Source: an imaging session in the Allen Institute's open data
# A motor cortex neuron goes quiet, then comes back tied to the approach of its reward

A thirsty mouse could bring a water port to its mouth by activating one neuron in its motor cortex. That neuron had been bursting freely at rest. Once rewards began, its burst rate fell by about 70%. Water came anyway, because the apparatus was set so that even the cell's resting glow made the port creep forward.

Over the next quarter of an hour the task was made harder and the neuron came back. It ended the session bursting about as often as it had at rest, 14 times a minute. What stood out was when the bursts came. They were rare while the port was far away and likeliest once it had crept about 3 mm, and so finished a journey already under way. Midway through the session the cell also began to respond at the start cue. And it burst again after the water had arrived, when bursting could earn nothing.

This is one conditioned neuron in one mouse, with no control session in which reward was disconnected from the cell. The changes are measured; calling them learning is an interpretation.

## The circuit and the task

The upper layers of motor cortex combine sensory input with activity related to upcoming movement, and their neurons excite one another through local connections. In ordinary skill learning nobody knows which of these cells matter for success. A brain-computer interface settles the question by letting the experimenter choose.

Other work shows that mice raise the chosen cell's activity within tens of trials while most neighbours change little, and that local connectivity changes too (Daie and colleagues, 2026, a bioRxiv preprint on this task). In that study the conditioned cell gained activity mainly around the last second before reward, with minimal change early in the trial.

Here, 22 hand-picked cells were imaged 150 µm deep in primary motor cortex, at about the top of layer 2/3, at 58 frames per second. The mouse was a male of about three months from a Cas9-expressing line. The records do not give the calcium indicator, the cell types, any gene editing or the amount of earlier training. The mouse sat in a tube, so running was not measured. A 104-second rest recording preceded 91 trials lasting about 15 minutes in all.

Each trial began with a sound. The port then had 10 seconds to travel 7 mm, at a speed set by the conditioned cell's brightness, and a lick at the end released water. The port withdrew after a pause of at least three seconds, once the cell was briefly quiet. At about trials 14, 26 and 68, the signal needed for the journey was raised to 1.2, 1.7 and 2.4 times its starting value. The port arrived on 88 of the 91 trials; records of water end at trial 72 and of licks at trial 79. The port's control signal matched this cell far better than any other.

Activity is given as ΔF/F, the fractional rise in fluorescence above baseline. A "burst" is a calcium transient exceeding 0.45, and probably reflects several spikes.

## The conditioned cell fell quiet, then recovered

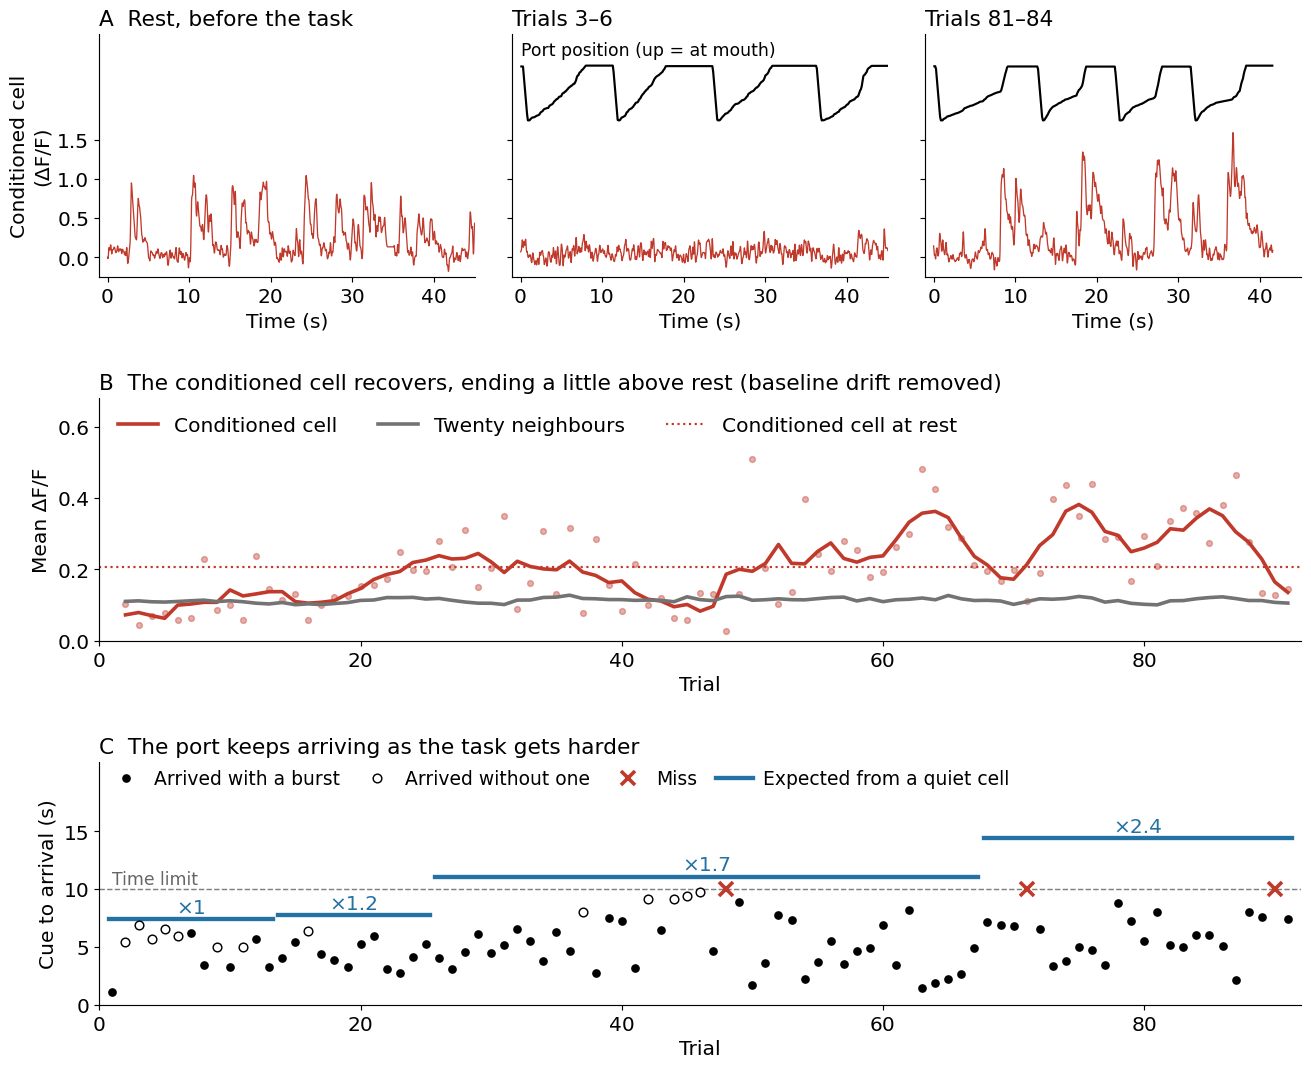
At rest the cell burst 13.8 times a minute. It drove the first trial to completion in 1.1 seconds, and then its rate fell to 3.9 a minute over trials 2–13. The threshold for moving the port lay below the cell's baseline fluorescence, so a quiet cell still delivered water in six or seven seconds. Baseline and noise supplied about three quarters of the port's drive in these trials.

From trial 26 a quiet cell would have needed about 11 seconds, so close to the limit that five trials succeeded without a burst. From trial 68 it would have needed 14–15 seconds. Across the four difficulty levels its mean activity was 0.06, 0.14, 0.20 and 0.29, a trend that survived shuffling of ten-trial blocks (p < 0.01). The early activity, replayed at the final difficulty, would have succeeded on only 2 of 12 trials. The late activity succeeded on 22 of 24, in a median of 6.3 seconds.

Much of this rise was recovery. The burst rate was back to 11.9 a minute in trials 14–25, before bursts were needed, and then levelled off at about 14. The cell's baseline also crept up by 6% during the task. Measuring each period against its own baseline leaves a clear rise from early to late trials (0.10 to 0.27), but only a modest margin over rest (0.20). Measured this way, the typical burst lasted about a second both at rest and at the end.

The brighter baseline itself helped to move the port. Given that baseline, the early activity would have met the hardest setting on 5 of 12 trials. Resting activity would have met it about nine times in ten, up from a little over half, and as often as the cell really did.

Progress was also reversible. In trials 42–49 mean activity sank to 0.08 and the median trial took 9.2 seconds. On trial 48 the port came within 0.2 mm of its goal and no lick touched it, although on the other seven the mouse licked ahead of arrival as usual. Over the next 18 trials the median fell to 3.7 seconds.

One reading is that the cell follows a behavioural state that the mouse can enter and leave. Settling down to easy water may have removed its usual input, and a harder task may have brought that input back. Part of the initial drop could also come from choosing a cell because it happened to be active at rest.

## Bursts followed the port's position more than the clock

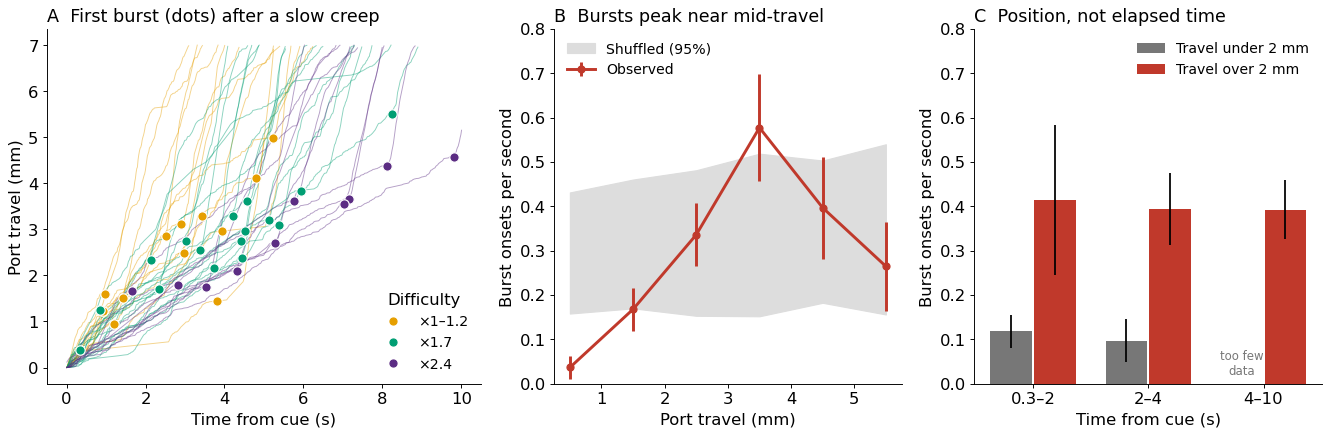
The cell tended to be quiet while the port was far away. From trial 14 onward, leaving aside the cue response of the first 0.3 seconds, new bursts began at 0.04 per second in the first millimetre of travel and at 0.58 per second between 3 and 4 mm. Many late trials therefore had a slow creep and a sudden finish.

A closed loop can fake such a pattern, since any burst pushes the port forward. But bursts were 3.6 times as likely to start beyond 2 mm as before it. When the same activity was shifted in time and allowed to drive a simulated port, that ratio was only 0.7–1.7 (95% range), and none of 1,000 shuffles reached the real value.

The port's varying speed separates position from elapsed time. Between two and four seconds after the cue, bursts began at 0.10 per second if the port had travelled less than 2 mm and at 0.39 if it had travelled farther. Beyond 2 mm the rate stayed near 0.4 however much time had passed. Position remained the better predictor when the cell's own recent activity was allowed for.

In 38 trials the port had only crept before the first burst. As the task went from easy to intermediate to hard, that burst came later, at medians of 2.9, 4.3 and 5.5 seconds. It came at about the same place: 2.7, 2.7 and 3.1 mm. The scatter was wide, so this is a preferred zone and not a sharp trigger point.

The larger departure from rest was the early silence. At rest, and between trials, a quiet cell began a new burst about 0.3 times per second. Over the first 2 mm the rate was a third of that, while the remaining approach averaged only slightly above it. Nor was the pattern clearly new. Even in trials 2–13, activity averaged 0.01 before 2 mm and 0.19 at 3–6 mm, though a few trials supplied most of the difference.

The feedback may thus run both ways: the cell moves the port, and the nearing port releases or recruits the cell. In the published version of the task, a pole on the port lets the whiskers sense its approach. One guess is that the mouse waits while the port is distant, that such contact prompts it to get ready to drink, and that the cell belongs to that preparation. The first burst of the approach led the first tongue contact by a median of 1.3 seconds. Touch, expectation and an unrecorded movement would all fit. On this view the creep carried the port to where the cell could take over.

## A response to the start cue appeared midway

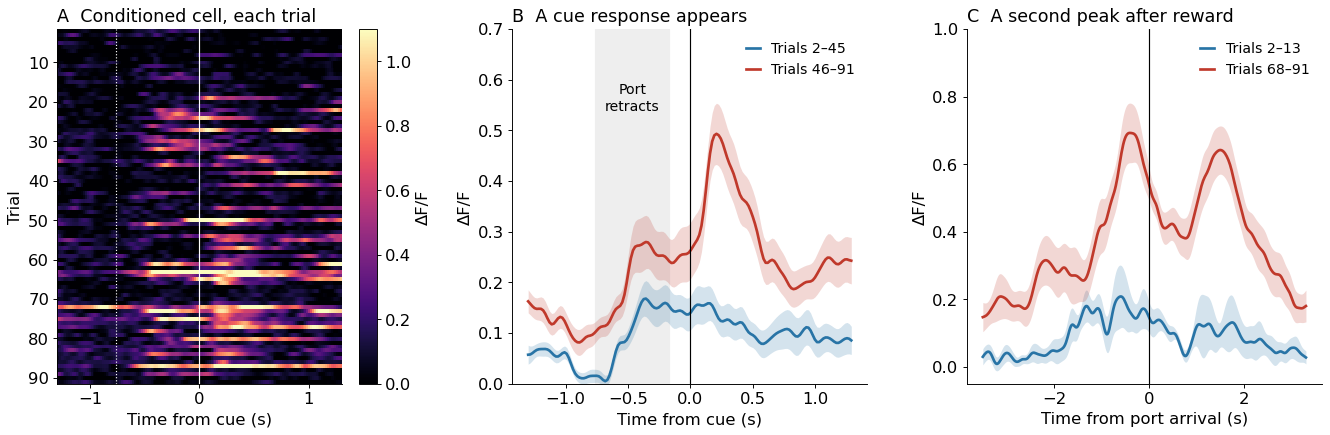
In trials 2–45 the cue added nothing on average: activity changed by −0.01 across its onset. In trials 46–91 it stepped up by 0.20, beginning about 0.1 seconds after the cue and peaking near 0.2 seconds. Steps larger than 0.2 occurred on 5 of 44 trials in the first half and 20 of 46 in the second (p < 0.001). A busier cell does not explain this, since none of 5,000 time shifts of the late activity produced so large an average step. No other cell's step exceeded 0.06.

The response was strongest just after the lapse (0.28 in trials 50–67) and had weakened to 0.09 by the last 14 trials. Second-half trials with a cue response took a median of 3.8 seconds, and those without took 7.3. Some of that advantage is simply the burst moving the port.

The cell also responded to the port's withdrawal, which began about three quarters of a second before each cue. So did six other cells. That response was present by about trial 25; the cue response came later and was more selective.

The published study found little change early in the trial, but it examined only the first 40 trials, when this cell had no average cue response either. An input signalling trial onset may have been strengthened later, since a burst at that moment shortens the wait for water. Alternatively, a more excitable cell may have begun to reveal an input it always had. The sound is the probable trigger but not a proven one, because it closely followed withdrawal and the port started moving with it.

## Activity grew just as much when it could earn nothing

Activity during the port's approach rose from 0.06 in trials 2–13 to 0.23 in trials 68–91, and in its last second from 0.17 to 0.59. Activity one to three seconds after arrival rose from 0.09 to 0.44. In the late trials, 57% of the cell's bursting time fell in the intervals when it did not control the port, which made up 41% of the time.

The published study attributed increased activity after reward to lingering activity from the approach. Here the late average had a second peak, 1.5 seconds after arrival and nearly as high as the first, just after licking usually ended. Brain movement during licking may deepen the dip between the peaks, but a decaying calcium signal could not climb back to 0.64.

So the change was not restricted to the moments that paid. A general rise in the cell's responsiveness would explain this economically, by amplifying inputs at the cue, the approach and the end of drinking alike. Two cells that were strongly correlated with it at rest already had an after-reward peak in the first trials, so a suitable input was probably present nearby.

## The rise was largest in the cell and its strongest partner

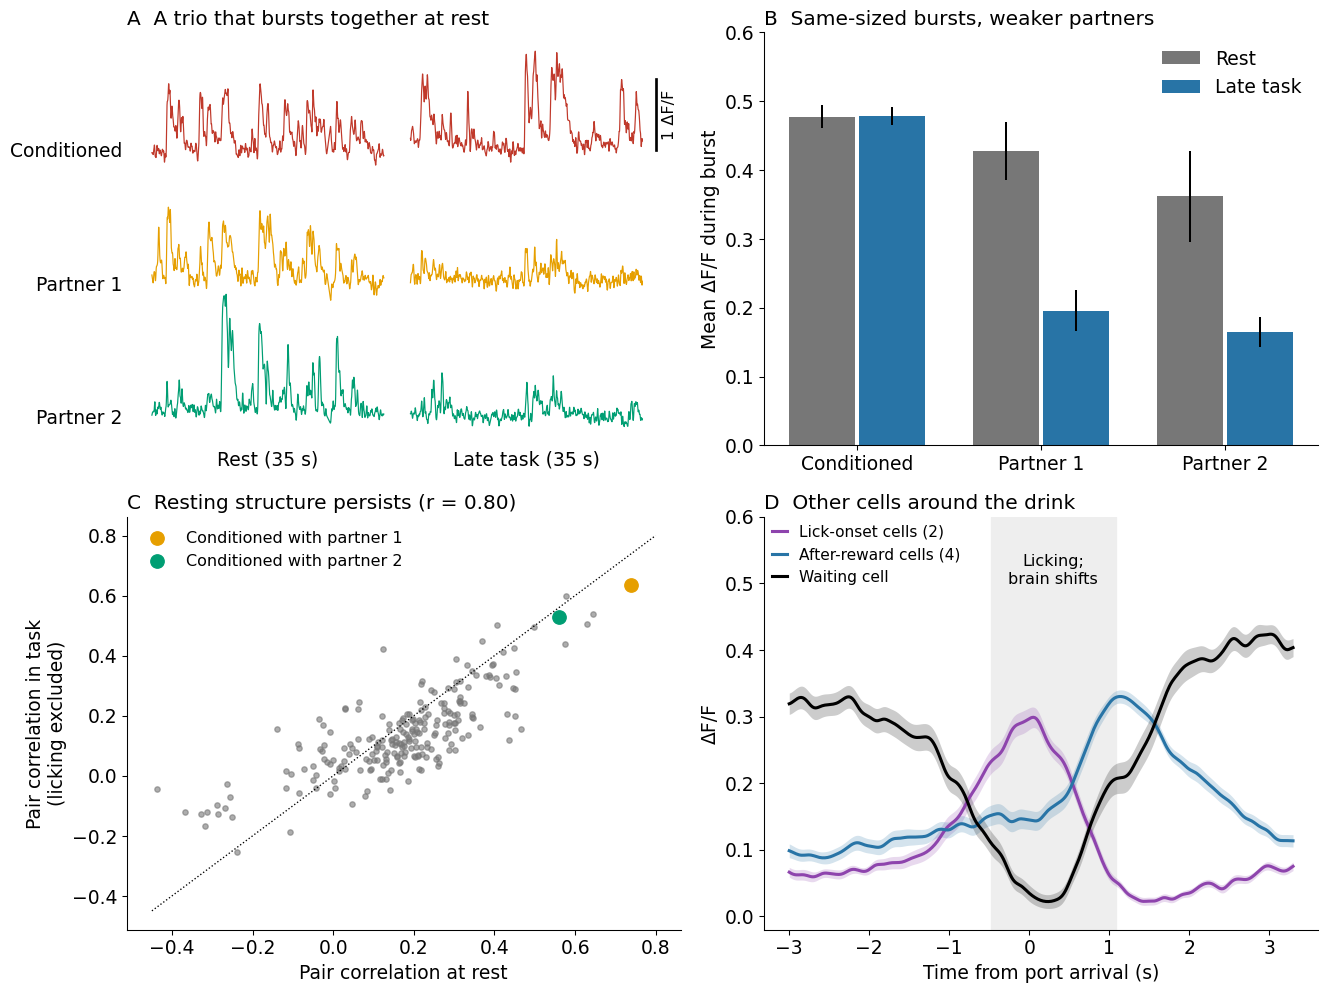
Between early and late trials the conditioned cell gained 0.23 in mean activity, the most of any cell. One neighbour, called partner 1 here, gained 0.13. The other twenty changed by a median of 0.004, ranging from −0.10 to +0.08. A general brightening of the tissue therefore cannot explain the rise. Nor can licking, since with drinking periods excluded the conditioned cell still went from 0.02 to 0.19. Removing each cell's own baseline drift left gains of 0.16 for the conditioned cell and 0.07 for both partner 1 and one other correlated cell.

Partner 1 was the cell most tightly correlated with the conditioned cell before the task began (r = 0.74). A second sharply bursting cell, partner 2, often joined them (r = 0.56). All three became quieter when rewards started. Resting correlation was not a general guide to which cells would gain, however: without partner 1, the relationship was weak.

The conditioned cell came back with less of its company. During its bursts of matched size, partner 1 averaged 0.43 at rest but 0.20 late in the task. Partner 2 fell from 0.36 to 0.16, a less certain change that shrank when baseline drift was removed. This weaker recruitment was already present in the middle trials, so it may distinguish task from rest more than early from late learning. A third correlated cell, with slower signals, was recruited about equally in both conditions.

Of partner 1's 99 bursts during the task, 98 coincided with activity in the conditioned cell, so it could be a branch of the same neuron. The two shared no frame-to-frame noise and their relative size changed about twofold, which rules out a simple duplicate measurement but does not prove that they are separate cells.

A plausible account is that a common input drives the whole trio at rest, while the inputs at work during the task favour the conditioned cell.

## The resting circuit remained recognisable

The cells differed greatly in how much they fired. Burst rates during the task ran from 0.2 to 11.8 a minute, with a median of 3.6. Nine of the 22 cells burst about once a minute or less. The conditioned cell was tied for the highest rate, with fast-rising events that typically lasted 0.9 seconds. A few others had slow swells lasting about two seconds. Because the cells were hand-picked, these figures probably overstate the activity of the layer as a whole.

Pairs that fluctuated together at rest did so in the task. Across all 231 pairs, resting correlations predicted task correlations outside licking with r = 0.80, whereas shuffled cell identities rarely exceeded 0.26. The match was as good in the second half of the session (0.77) as in the first (0.75).

This agrees with work in monkeys showing that rapid interface learning largely reuses existing patterns of joint activity (Sadtler and colleagues, 2014; Golub and colleagues, 2018). Stable wiring and shared inputs are the probable basis. Stray light from surrounding fibres will add to the similarity, though it remained 0.65 without the signal common to all cells. Stable correlations do not exclude changes at particular synapses.

## Drinking organised the neighbours, and also moved the brain

Most of the visible structure in the other cells surrounded the drink. The mouse licked before the port had fully arrived on 93% of rewarded trials with lick records, typically starting half a second early and stopping about a second after arrival. Two cells brightened as licking began. Four peaked 1.0–1.4 seconds after arrival, as licking ended. One of those four lost half its response over the session, while licks per trial fell from 17 to 11.

One "waiting" cell did the reverse. It was active about half the time, began to fade a second before the first lick, and dropped from 0.33 to 0.01 once licking was under way. At rest it was negatively correlated with about 16 of the other 21 cells. It may be a tonically firing neuron that is inhibited whenever the animal acts. Together these cells suggest a local sequence of waiting, starting to lick and finishing.

This is the least secure finding. Licking shifted the image by about 4 µm, many cells dimmed abruptly at the first lick, and all 22 showed some modulation around arrival, even the nearly silent ones. Measures of image disturbance predicted 28% of the waiting cell's variance and about 20% for the lick-onset cells. Movement of the tissue and true movement-related firing cannot be fully separated in those cells. The same measures predicted only a few per cent of the conditioned cell's variance, and its cue and approach bursts usually began before tongue contact.

## What the session suggests

The mouse kept earning water with a neuron that could already do most of what was needed. Its bursts returned and clustered around the events of the trial, while the surrounding pattern of correlations held steady. Whether the mouse found a movement or state that drives this cell, or the cell's own inputs changed, remains open. The position result offers a direct test: if the approaching port releases the neuron, then moving the port to mid-travel by motor command should bring bursts forward, and removing the creep should make the task much harder to discover.

